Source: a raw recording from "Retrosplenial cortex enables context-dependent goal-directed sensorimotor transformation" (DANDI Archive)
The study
Thirsty head-fixed mice lick for water within 1 s of a brief whisker deflection, rewarded only in one of two background noises; licking after a tone is always rewarded. The authors ask how context changes cortical activity flow from sensation to movement. In some sessions a blue laser is aimed at one cortical site per trial.

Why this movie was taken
It is one of many sessions, a calcium-insensitive control for signals not due to calcium. Awake mouse PB195 carries tdTomato (line inferred), probably without ChR2. Left dorsal cortex, widefield through the skull; no single cells. One dF/F panel, -1.9% (black) to +4.1% (white), each pixel's 25th percentile subtracted, no haemodynamic correction. Anterior right, lateral up, midline along the bottom; the top right corner is outside the brain. Pixels stated as 27.8 µm; 2x enlargement. Five raw frames (50 Hz) are averaged per frame, 0.1 s apart. Four 5 s trials are joined without the pauses, in brown noise (whisker unrewarded): 0 s no stimulus, laser at x 49%, y 31%; 5 s no stimulus, laser at x 83%, y 74%; 10 s whisker; 15 s tone, first lick about 15.6 s, water. In the last two the laser is at a control site off the left edge. Laser timing is uncertain; other movements are unlisted.

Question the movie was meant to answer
Without a calcium sensor, does brightness change around the laser, stimuli or licking, and if so where and when?

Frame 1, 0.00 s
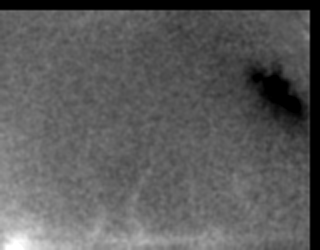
The system is the left dorsal cortex of an awake mouse, seen through intact skull: visual and retrosplenial areas toward the back, somatosensory whisker cortex laterally, motor and frontal areas in front. Normally a whisker deflection excites barrel cortex and activity spreads to motor areas, where context helps determine whether the mouse licks. Here the cells carry tdTomato, whose emission does not follow calcium, so spiking should not directly brighten them. What can change the signal is haemoglobin in the overlying and penetrating vessels, which absorbs excitation and emission light, along with brain movement, intrinsic fluorescence and stray laser light. The trials test whether laser, whisker, tone or licking produces such changes.

At the start of this no-stimulus trial, most of the cortex sits near its low baseline, with no focal change at the laser target in the central-lateral cortex. The posterior midline is brighter, and faint bright lines run laterally from the midline, as draining veins would; slightly less blood there, or a small brain shift, could explain both. A strong dip hugs the anterolateral brain margin. Its sharp, irregular outline suggests edge movement or changing light at the border more than a cortical response, but one frame cannot separate these from a vascular change.

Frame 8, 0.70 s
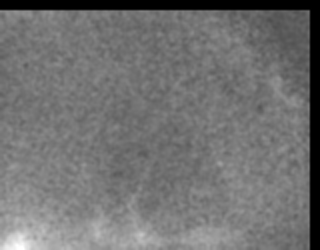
The anterolateral margin recovers too fast for a vascular response, which supports the movement or border-light reading. Its deep dip mostly disappears within 0.1 s and is nearly gone by 0.2 s, then the same border turns faintly brighter than the adjoining cortex. Blood-volume changes usually take around a second or more. A brain edge shifting and settling, perhaps with a facial or body movement, would explain the sharp outline and reversal, although a brief light change at trial start remains possible.

The posterior midline and the vein-like lines follow a different course: they fade at 0.1 s and return by about 0.4 s, without the dip returning. One simple displacement therefore does not explain both. Breathing-related or venous pulsation is a possible cause.

Much of the cortex also brightens by 0.5–1% from 0.1 s while the far corner outside the brain stays almost level, arguing against a uniform lamp change. The laser target shows no focal change.

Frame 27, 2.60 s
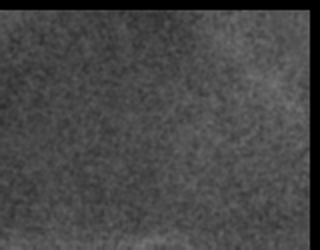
Dorsal cortex loses about 1% of its tdTomato signal without any task stimulus, and the loss comes in pulses, which points to breathing-paced filling of the large veins on top of a slower change. Posterior-medial tissue drops by 0.5–1.2% within 0.1 s at 0.8, 1.4, 2.0 and 2.6 s, recovering partly or more slowly each time. In other work, head-fixed mice breathe at about 2.5 Hz when regular (PMC6893036), so a 0.6 s cycle is slow but plausible; no breathing record exists here. Beneath these steps the whole cortex drifts down from about 1.5 s, as a movement- or arousal-linked rise in blood volume could produce. The corner outside the brain loses only about 0.2%, so lamp dimming alone is unlikely.

The laser target is not the centre of the change: the lateral edge beyond it darkens most at first, then the dimming spreads into posterior-lateral cortex.

Vein-like lines, including one in frontal cortex, stand out around 1.0–1.3 s; the frontal one fades abruptly with the 1.4 s step. The posterior midline and anterolateral margin also dim.

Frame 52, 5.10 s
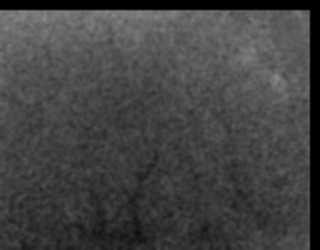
The medial cortex and its veins dim again and more deeply, so the earlier dip was not a single event that ended. By 3.0 s the cortex has regained only about half of its loss. Medial tissue steps down again at 3.1–3.2 s, then loses about 1.3% within 0.1 s at 3.6 s, when the frontal vein and others turn dark. The spacing of about half a second again suits breathing-paced venous filling; a rise in blood volume alone would be slower. Medial cortex recovers by about 4.5 s and makes a smaller dip at 4.6–4.7 s.

The anterolateral margin keeps its own schedule. It falls from bright to a sharp dark patch between 3.3 and 3.4 s, before the medial step, stays low to 3.8 s, and is bright again by 4.0 s. Brief facial or body movements could shift this edge, though none is documented here.

The next trial opens at 5.0 s, after an unrecorded pause, with medial cortex about 2% lower and all three veins clearly dark. By 5.1 s part of that is regained while the margin loses about 1%. The dimming spans the medial cortex rather than centring on the new frontal laser target, so a local laser effect is not evident.

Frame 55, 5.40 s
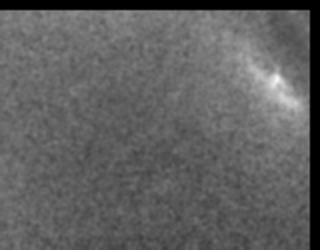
The brain probably shifts abruptly against the skull here. The anterolateral margin, only faintly bright at 5.2 s, gains nearly 2% by 5.3 s, its brightest points reaching the top of the dF/F range, while the far corner outside the brain hardly changes. A body-driven push could carry tdTomato-bearing tissue into this edge, though no body movement is documented here.

The medial cortex first dims a little more, with its vein-like dark lines, including a frontal one, still clear at 5.2 s. It then regains roughly 1–1.5% by 5.4 s and the lines weaken. That is too fast for ordinary neurovascular clearance; a rapid pressure-driven emptying of veins, or displacement, fits better.

The margin fades slightly at 5.4 s while medial cortex is still brightening. No spot forms at the medial frontal laser target, although scattered laser light reaching the edge cannot be excluded.

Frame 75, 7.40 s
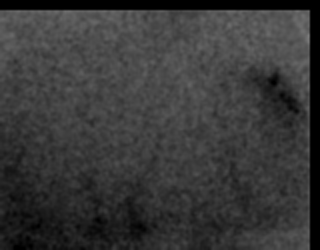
The brain edge holds its new position, or the light on it, for nearly two seconds, then swings back and forth. The anterolateral margin stays bright, with brief peaks at 6.5 and 7.0 s, then drops by about 2% in 0.1 s to a dark band at 7.2 s along the same irregular outline. It returns above baseline at 7.3 s and is dark again at 7.4 s, while the far corner outside the brain brightens only slightly at 7.2 s. Reversals this quick are too fast for blood volume, and the nearly level corner argues against lamp dimming; an edge that rocks against the skull is likely.

Cortical blood probably adds separate components. Most of the cortex brightens to about 6.1 s, and the posterior midline and vein-like lines stand out bright at 6.3–6.5 s. Posterior-medial tissue then steps down at 6.6 s and fades by 7.0 s, before the margin flips. At 7.4 s it loses about 1.5% within 0.1 s and the veins turn dark, so sudden venous filling, perhaps with a breath or body movement, joins in.

The frontal laser target shows no separate spot; the faint dark line near it resembles the frontal vein seen earlier.

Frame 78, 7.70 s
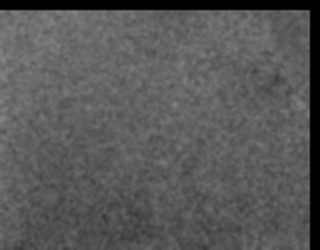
The brain probably settles after overshooting its resting position. The dark band along the anterolateral margin changes little by 7.5 s, weakens by 7.6 s, and is almost level with neighbouring cortex at 7.7 s, with a small bright patch at its anterior end. The far corner outside the brain stays level throughout, so a changing lamp does not explain the margin.

Medial cortex leads this recovery. Posterior-medial tissue regains roughly 1% of its tdTomato signal in the first 0.1 s and about 1.5% by 7.7 s, while lateral cortex gains less, and the dark vein-like lines fade. Sideways movement alone does not explain that lead; a brief pressure change that filled and then emptied midline veins, or a shift in depth, could. Neurovascular clearance would be slower.

The faint line near the frontal laser target fades with the others, so no local laser effect is evident.

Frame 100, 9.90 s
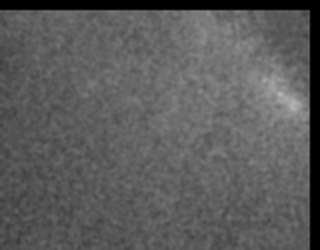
The brain edge shifts again, with no documented stimulus or lick, and gives one brief extra jolt. The anterolateral margin brightens to about +1.3% by 8.1 s and stays near that level, jumps to about +2.6% at 8.8 s, and loses most of that jump within 0.1 s. It remains moderately bright to 9.9 s. The far corner outside the brain barely changes, which again fits edge movement better than a lamp change.

Posterior-lateral cortex and the lateral rim stay raised from 8.1 s, peak with the jolt at 8.8 s, then lose roughly 1% of their tdTomato signal by 9.2 s. Their slower fall suggests tilt or a depth shift, or rising blood volume, after the jolt itself has ended.

Posterior-medial cortex follows a third course, with sudden steps down at 7.9, 8.6 and 9.3 s, each partly recovered afterwards. This repeated spacing of 0.7 s resembles the earlier pulses and again suits breathing-paced filling of midline veins. The vein-like lines stay indistinct, and the frontal laser target shows no separate spot.

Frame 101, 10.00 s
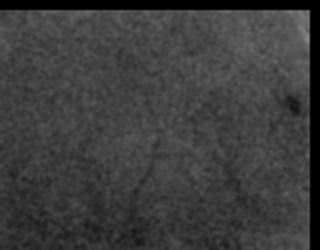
The mouse enters the whisker trial with its cortex in a different vascular and positional state. Because of the unrecorded pause, this is not a change over 0.1 s. Most of the cortex holds roughly 0.5–1% less tdTomato signal than at the end of the previous trial, with the deepest loss along the medial cortex. Branching vein-like lines, including the frontal one, are dark again, so fuller or displaced veins toward the midline probably absorb more light, as at 5.1 s.

The brain edge also sits differently: the anterior end of the margin, bright at 9.9 s, is now a small dark patch, while the area beyond it is brighter than the cortex. These opposite signs again favour displacement over lamp change.

The lateral whisker cortex shows no separate spot, and nothing focal marks the posterior border nearest the off-brain laser. One frame cannot exclude a later whisker-linked change, but the medial dimming is not centred on barrel cortex and resembles the state at the start of the previous, no-stimulus trial.

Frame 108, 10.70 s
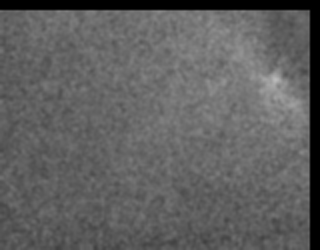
The cortex repeats the sequence seen at the start of the previous, no-stimulus trial, so the whisker stimulus, listed at 10.0 s, is not needed to explain it. Medial tissue first loses more tdTomato signal, with the branching veins and the frontal vein darkest at 10.1 s. Both then recover: the veins are nearly gone by 10.4 s, and medial cortex has regained roughly 1.5% by 10.7 s. Veins filling and then emptying under a pressure change, perhaps with some brain displacement, would fit this speed.

The brain edge probably moves too, more gradually than in the 5.3 s jump. The small dark patch disappears within 0.1 s, then the anterolateral margin brightens steadily to about +1.4% on average while the far corner outside the brain stays near level. Lateral and central cortex brighten with it, so falling blood volume or a depth shift may add to the edge movement.

Barrel cortex shows no separate spot or spread toward motor areas: relative to its surroundings it stays within about 0.1%, as in the no-stimulus trials.

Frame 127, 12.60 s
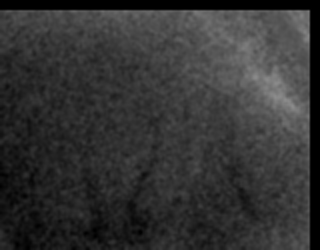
The medial cortex and its veins change in sudden steps while the brain edge relaxes slowly. The anterolateral margin brightens to a peak around 11.2–11.4 s, then fades without flipping dark as it did at 7.2–7.4 s. Medial tissue steps down at 10.8 s, recovers as most cortex brightens to 11.3 s, and steps down again at 11.5–11.6 and 12.2 s. Steps this sharp, about 0.6–0.7 s apart, resemble the pulses of the earlier trials and again suit breathing-paced venous filling, with a slower decline after 11.3 s that rising blood volume may supply. The corner outside the brain changes far less, arguing against lamp dimming.

The final fall is the deepest: posterior-medial tissue loses about 1.4% between 12.5 and 12.6 s and the branching and frontal veins reappear dark. Pressure-driven filling of veins, or a depth shift, fits this speed; neurovascular filling does not.

Barrel cortex is not the centre, so a whisker-evoked response is not evident.

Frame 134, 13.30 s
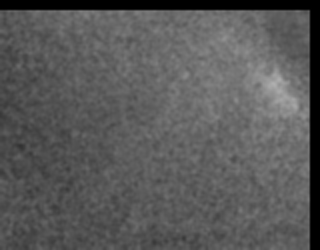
The dimmed medial cortex recovers suddenly, and the brain edge then moves again. Medial cortex stays as dim at 12.7 s, regains about 0.9% of its tdTomato signal within 0.1 s, and is brighter still by 13.0 s. The frontal vein weakens first, and the branching vein fades with the rebound. A recovery this fast fits veins briefly filling and emptying under pressure, or displacement, rather than arterioles relaxing. Another step at 13.2 s, about 0.6 s after the last, continues the pulsed pattern.

The anterolateral margin does not follow the medial cortex. It fades to the level of neighbouring tissue at 12.8 s, just as medial cortex recovers, then brightens to about +1.4% by 13.3 s while the corner outside the brain changes little. At 13.2 s posterior-medial cortex dips as the margin climbs. Such independent changes suggest that edge movement and venous pressure have separate causes, and neither resembles a lamp change.

Barrel cortex shows no separate response.

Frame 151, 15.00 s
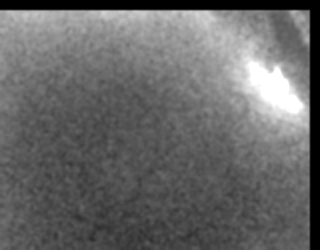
The brain edge, or the light falling on it, starts to change before the tone trial begins. In the last 0.2 s of the whisker trial, with no documented lick, the anterolateral margin climbs by about 1% and its brightest points pass the +4.1% display limit by 14.9 s, while the frontal vein turns dark. After an unrecorded pause the tone trial opens at 15.0 s with the margin brighter and wider still, and medial cortex remains dim with the veins less distinct. A large shift could brighten the margin. However, its smooth halo, the brighter lateral and posterior rims and a new bright strip outside the brain suggest altered lighting as well. The first lick comes about 0.6 s later, so it cannot be the cause.

Earlier in this interval the whisker trial ends without a separate barrel-cortex response. Most cortex brightens to 13.6 s, medial and posterior tissue dips sharply at 13.9 s, recovers, peaks again at 14.5 s and dips at 14.6–14.7 s. Venous pressure fits these rapid, regularly spaced reversals better than a single slow rise in blood volume.

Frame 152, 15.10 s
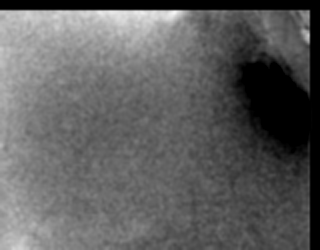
The brain probably lurches against the skull here, moving its anterolateral edge the opposite way. Within 0.1 s the margin swings from above +4.1% to below −1.9%, at least 6% and the largest change so far. This is far too fast for blood to accumulate. The dark zone also reaches farther into frontal cortex than the bright patch did, with a graded border, so tilt or altered lighting may add to sideways movement.

Tissue elsewhere gains tdTomato signal: medial cortex by roughly 0.5–1%, and the posterior midline and posterior rim more. Such opposed signs argue against lamp dimming. The lateral rim lies toward auditory cortex, but a calcium-insensitive signal brightening alongside distant borders is not evidence of a tone response in auditory neurons. The posterior rim could include scatter from the off-brain laser.

The tone is listed at 15.0 s and the first lick is still about 0.5 s away, so a startle or preparatory body movement is plausible but undocumented. In another session of this mouse, without a laser, the margin falls equally fast at a tone that brings no lick response, so neither licking nor laser light is required for such a swing.

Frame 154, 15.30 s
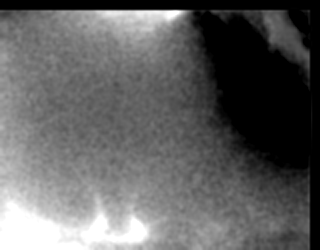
The brain probably keeps moving away from its anterolateral edge while the large midline veins lose blood or shift. The dark zone at the margin spreads steadily through 15.2 and 15.3 s, reaching the lateral border and farther into frontal cortex, so the 15.1 s change began a sustained displacement rather than a brief lurch.

Posterior-medial tissue brightens at 15.2 s and exceeds +4.1% by 15.3 s, with two points tapering laterally from the midline like veins joining the sagittal sinus. Less haemoglobin there would unmask tdTomato light; brighter tissue moving under dark vessels would look similar. Stray light would also produce a larger dF/F over dark vessels, but the posterior rim does not brighten in parallel and its lateral corner darkens, arguing against off-brain laser scatter.

Central cortex, including barrel cortex, changes little. These changes precede the first lick by about 0.3 s; jaw or body movement preparing it is plausible but undocumented.

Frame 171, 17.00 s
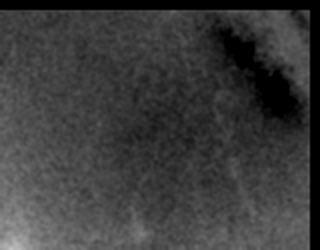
The brain probably shifts back and forth while the mouse licks and drinks, while blood slowly builds up in the cortex. The dark anterolateral margin persists through the first lick near 15.6 s, narrows by 15.9 s, widens again at 16.4–16.7 s, and shrinks to a thin strip by 17.0 s. The posterior midline and its vein-like points are beyond +4.1% for most of the time to 15.9 s, fade at 16.2 s, rebound at 16.4 s and are nearly gone by 17.0 s. Such fast reversals favour displacement or venous pressure; the lateral rim, bright before the lick, is dark by 16.2 s and only partly recovers by 17.0 s, so the movements are not identical.

Central cortex loses about 1–1.5% of its tdTomato signal between 15.9 and 17.0 s and stays dim when the midline rebounds. That separate course suits a movement- or arousal-linked rise in blood volume, now deepest in central-frontal tissue, where the frontal vein appears faintly brighter than its surroundings. These changes accompany licking without a calcium sensor, but need not follow from it: in another session this mouse shows a similar central loss within about 1.3 s of a tone without a lick response.

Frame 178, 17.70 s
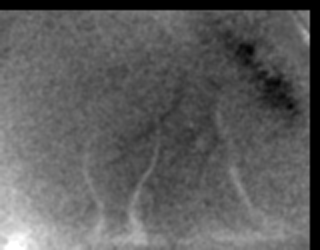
Blood in the large midline-draining veins probably comes to absorb less light, while arteries in the dimmer central cortex may be fuller. The frontal vein is already bright at 17.0 s; the two veins joining the sagittal sinus emerge at 17.1 s, and all three strengthen through 17.6 s, the middle vein from about 0.1% to 0.5% above its flanks. Thin dark branches appear in central cortex by 17.2–17.3 s, near the lateral tip of the middle vein, and remain at 17.7 s. In other work, locomotion raises oxygenation in cortical tissue, arterial and venous blood (PMC6893036); oxygenated veins absorbing less tdTomato emission, with arteries carrying more blood, would give this opposite contrast. The build-up over about half a second favours a blood change over a single displacement, though the first 0.1 s step in the middle vein leaves room for venous pressure.

The brain edge moves on its own schedule. The dark anterolateral margin changes modestly to 17.6 s, then loses about half its depth by 17.7 s while the veins stay sharp, so edge displacement alone does not explain them.

Central cortex regains roughly 0.7% but remains dimmest, so some of the earlier loss was reversible within a second.

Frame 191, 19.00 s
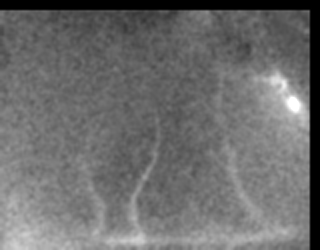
The brain edge probably shifts back and forth several times while the draining veins hold a steadier blood state. The anterolateral margin is dark at 17.9–18.0 s, bright at its anterior end at 18.1 s, dark again within 0.1 s at 18.2 s, largely recovered at 18.3 s and once more below −1.9% along a broad band at 18.4 s. It then stays moderately dark to 18.9 s and exceeds +4.1% at 19.0 s, while the far corner outside the brain barely changes. Licking could drive this, but later lick times are not given, and in other work mouse strains lick roughly 9–10 times per second (PMC3364982), too fast to follow in 0.1 s averages.

The middle and frontal veins stay bright through both extremes of the margin, their lines remaining within about 20 µm of the same place and without a dark flank. That favours less absorption by venous blood, perhaps from higher oxygenation, and makes sideways displacement of central cortex unlikely; a rocking or locally lit edge is then easier to accept than a shift of the whole brain. The posterior-medial corner fluctuates more, so pressure or movement still contributes there.

The thin dark branches fade by about 18.6 s, perhaps as arteries relax, while the lateral rim dims from 18.2 s and recovers with the margin at 19.0 s.

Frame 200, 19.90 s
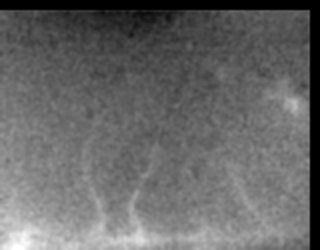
The brain probably makes one last push against its anterolateral edge, then settles within about 0.4 s. The margin widens well beyond +4.1% at 19.2 s, fades through 19.3 and 19.4 s, and is only a small bright patch from 19.6 s on. Most of the cortex is slightly brighter at 19.2 s while the corner outside the brain stays near baseline, so depth or tilt probably changes too. The posterior-medial corner peaks alongside but stays close to +4% to 19.4 s, drops sharply by 19.6 s and partly rebounds, as venous pressure or movement could produce.

The draining veins change more slowly: they outlast the margin's fall, then all three lose about a quarter of their contrast by 19.9 s, perhaps as venous oxygenation begins to decline.

The lateral rim briefly brightens at 19.2 s, then darkens toward −1.9% at its outer border; blood or tilt could explain it.

Across the trials, sizeable signals arise without a calcium sensor, but none is focal to barrel cortex or the on-brain laser targets.

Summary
In this mouse's cortex, tdTomato reports no calcium, so the signal follows haemoglobin absorption, brain position and light reaching the tissue. In the first no-stimulus trial, the cortex dimmed by about 1% to 2.6 s, regained about half by 3.0 s, and medial tissue dimmed further at 3.6 s. The second opened at 5.0 s with dark medial veins; its anterolateral margin jumped bright at 5.3 s and flipped dark at 7.2 and 7.4 s. The whisker trial began with dark veins at 10.0–10.1 s, which cleared by 10.7 s and returned abruptly at 12.6 s. The margin began to brighten at 14.8 s, then swung by at least 6% between 15.0 and 15.1 s in the tone trial; posterior-midline tissue and veins exceeded +4.1% by 15.3 s, before the first lick. Central cortex then lost 1–1.5% by 17.0 s, draining veins stayed bright while the margin reversed repeatedly, and the edge largely settled by 19.6 s. Through the first three trials, posterior-medial cortex also dropped suddenly about every 0.6 s. Venous pressure and edge movement probably drove the fast changes; blood volume and oxygenation the slower ones.

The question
Partly. Brightness clearly changes without a calcium sensor, mainly at the anterolateral margin, posterior midline and draining veins. No separate spot above about 0.15% appears at either on-brain laser target or in barrel cortex. Similar signals arise without stimuli (3.6, 7.4 s), so whisker deflection is not needed to explain them. The largest changes surround the tone trial: the margin was rising before it, and the 15.1–15.3 s changes follow the listed tone but precede the first lick. In another session of this mouse, a tone with no lick response or laser brought the same margin swing and central dimming, so licking is not required. One trial per condition here, uncertain laser timing and unlisted movements prevent assigning causes or excluding small responses, stray laser light or preparatory movement.

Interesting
1. The same draining veins switch from dark (5.0, 7.4, 10.1, 12.6 s) to bright (17.6–19.9 s), keeping nearly the same place. Fuller veins may give way to more oxygenated ones; a change in depth or focus could contribute. The reversal is clear, its cause only moderately supported. Two-wavelength reflectance imaging with registration of raw frames would separate volume, oxygenation and shift.

2. The margin reverses within 0.1–0.3 s, including without stimuli and before licking, while central veins hardly shift sideways. Rocking of the brain edge or light altered by the moving face is more likely than a shift of the whole brain. Synchronised face video, abdominal EMG and tracking of fixed skull and brain landmarks would test this.

3. In the first three trials posterior-medial cortex and its veins darken in 0.1 s steps at intervals of 0.3–0.7 s, more evenly spaced than chance. Breathing changing venous filling is my best explanation, though the rate is below the 2.5 Hz reported for regular breathing in head-fixed mice (PMC6893036), and a heartbeat aliased by the averaging is not excluded. A breathing sensor and the unaveraged 50 Hz frames would decide.

